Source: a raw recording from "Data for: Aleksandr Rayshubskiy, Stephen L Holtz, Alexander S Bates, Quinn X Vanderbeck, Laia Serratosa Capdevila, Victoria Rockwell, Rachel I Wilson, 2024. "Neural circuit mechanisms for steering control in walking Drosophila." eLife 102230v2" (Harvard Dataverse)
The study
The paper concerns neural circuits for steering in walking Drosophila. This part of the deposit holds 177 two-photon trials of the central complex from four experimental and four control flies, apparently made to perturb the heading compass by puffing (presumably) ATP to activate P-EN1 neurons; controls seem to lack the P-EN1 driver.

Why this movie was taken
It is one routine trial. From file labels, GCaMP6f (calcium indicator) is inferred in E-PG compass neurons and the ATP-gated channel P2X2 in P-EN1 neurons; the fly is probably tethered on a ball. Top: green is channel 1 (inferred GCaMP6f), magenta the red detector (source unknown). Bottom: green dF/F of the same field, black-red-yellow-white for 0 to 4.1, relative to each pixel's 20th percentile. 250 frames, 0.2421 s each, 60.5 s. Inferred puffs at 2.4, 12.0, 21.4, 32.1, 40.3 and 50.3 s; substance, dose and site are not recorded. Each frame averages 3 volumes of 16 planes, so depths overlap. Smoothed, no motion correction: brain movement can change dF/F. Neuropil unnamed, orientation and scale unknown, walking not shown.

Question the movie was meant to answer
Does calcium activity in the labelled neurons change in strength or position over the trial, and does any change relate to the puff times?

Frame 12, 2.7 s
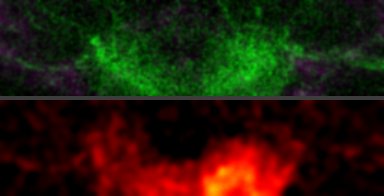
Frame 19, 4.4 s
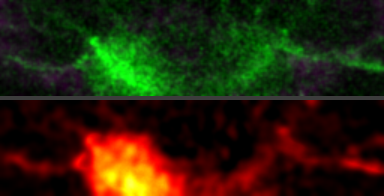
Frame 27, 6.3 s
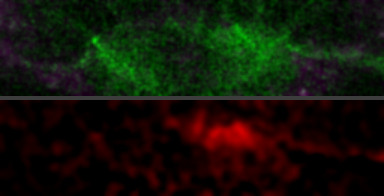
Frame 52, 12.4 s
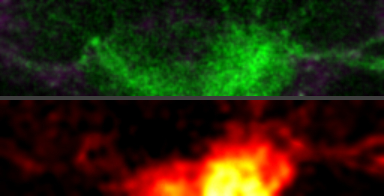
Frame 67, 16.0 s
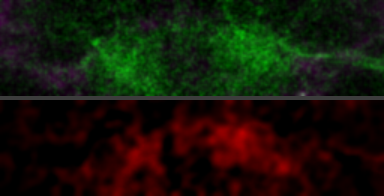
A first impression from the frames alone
All six inferred puffs send the E-PG peak to the same ring sector, one rarely occupied otherwise. Seen: at 2.7, 12.4, 21.9, 32.6, 40.8 and 51.0 s the new peak lies on nearly the same far lower arc. The old peak ranged from about a third to four-fifths of the scale, and its exact height on the original flank varied. In the sampled frames without a recent puff, peaks sit mainly on the original flank, the upper arc or the upper far flank. Raw GCaMP is also very bright at the destination (3.4, 41.3, 51.0 s), so a low dF/F baseline is not the whole cause. Inference: P2X2-driven P-EN1 cells may write a fixed heading into E-PGs rather than add a fixed rotation. The notes report that other trials of this fly, starting elsewhere, reached the same site; this movie alone cannot separate the two.

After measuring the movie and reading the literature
Each brain puff resets compass to same spot
In one fly, all 15 puffs examined (presumably ATP onto P-EN1 cells) moved the compass activity peak to nearly the same place on the ring wherever it had been; the authors state this themselves in their Methods and used it to time their puffs.

E-PG cells carry the fly's compass as one bump of activity on a ring. P-EN1 cells normally shift that bump when the fly turns. Here, according to the source paper, P-EN1 cells were made sensitive to ATP and puffed through a pipette in the protocerebral bridge. The first reader saw all six puffs send the bump to one place.

What cannot be tested comes first. In no movie opened was the pipette moved, P-EN1 activity imaged or walking shown. Which columns were hit, and whether the fly takes the new position as a heading, are therefore inferred.

The observation is correct: after 6 of 6 puffs the bump lay at 51-67 degrees, beginning within about a third of a second, and time-shifted puff trains never matched. Away from puffs it was near that site in 7 of 149 frames, though in 22 of 183 in trial 22. Raw brightness gives the same site and tissue outside the ring hardly moved. The red channel also rose 19-46% at the destination, in the proportion seen for spontaneous bumps, so it is probably green leaking into red.

In this movie all starts were on one flank, so fixed destination and fixed offset look alike. Two more trials of the same fly separate them. In 15 of 15 puffs the end angle was 47-67 degrees although starts and jumps were scattered; the slope of end on start was -0.015, with an interval far from 1. The weak point is that only 11 starts were clear and only two of those lay off the usual flank. Fly 19 landed repeatedly at one place (3 of 3), but from similar starts. In the one usable control the bump was not locked to seven puffs.

The likeliest explanation is anatomical: a pipette that stays put excites the same P-EN1 columns, which project to the same E-PG sector. The bump left within 2.5 s after 13 of 15 puffs, by either side, so the site is not held. Averaging over depth and 0.24 s could hide whether the bump jumped or swept, and the lower ring is out of view, but neither readily explains a puff-locked site.

This is not new. The Methods of the source paper say 'the bump tended to jump to the same location in every trial', and that this was used to time puffs for large jumps. That hand timing also explains the clustered starts. Captions show no end-against-start plot and figures were not viewable. Other papers opened show P-EN cells exciting E-PG cells or similar tools with other cells; two earlier Green papers could not be read. What remains is a number attached to a published remark.

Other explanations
1. Fixed rotation from similar starts: excluded for fly 17 across trials, though only 2 clear-bump puffs started far away; not excluded by the main movie alone nor for fly 19. About 5%.
2. Puffs timed by hand to maximise the jump: a real bias. It explains clustered starts and exaggerates 'rarely occupied'; it cannot fix the destination.
3. ATP acting without P-EN1, or a mechanical effect: control fly01 is not puff-locked (R 0.65, sector dF/F 0.22, about 37% of shifts as large) and motion is negligible. Only 1 usable control. About 2%.
4. Dye or bleed-through: the red rise is about 2% of the green rise and has the spontaneous slope in trials 06 and 07, so green leaks into red; dye as the source of the green signal is unlikely.
5. True maximum varies below the cut-off edge: not excludable; about 5%.
6. Projection and averaging: each frame averages 3 volumes and 16 planes. This can merge front and back of the ring and can hide whether the bump jumped or swept. It cannot easily create a puff-locked site that is absent from time-shifted trains and from control fly01.

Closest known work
Nearest: PMC12279373 (opened), the source paper. Same data, same observation in words. Left over: only a number (slope, spread), which is not a new phenomenon.
PMC5440168 (opened): optogenetic P-EN activation reliably evokes E-PG calcium ex vivo; same connection, imaged in the gall, no bump position.
PMC10881393 (opened): focal FC2 stimulation in given columns makes flies hold a given heading; similar logic of site setting location, different cells.
PMC10881397 (opened): P2X2 and ATP in the bridge with PFL2; same tool, different cells and readout.
Green et al. 2017 and 2019: the ids I tried from memory (PMC6320684, PMC7688015) are not in the open collection, so they were not checked.

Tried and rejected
A first shift test using the brightest frame in a 2.2 s window was too permissive: it gave R 0.97 in control fly01, whose bump visits the lower arc about every 5 s regardless of puffs; replaced by fixed latency. Ring centre 20 px down failed, sectors left the field. Control fly03 could not be unwrapped. A red-channel motion estimate over the whole field includes bleed-through from the ring, so it was redone on the margins. Jump versus sweep: frames 51, 90 and 209 show old and new peaks together, but 0.24 s averaging and the cut-off lower arc prevent a decision. My first draft said the bump often leaves within about 2 s; measured, it leaves the site (>30 deg) 1.7-2.5 s after 13 of 15 fly-17 puffs, and 3.3 and 4.9 s after the other two. No-puff trials were not opened (limit of five).

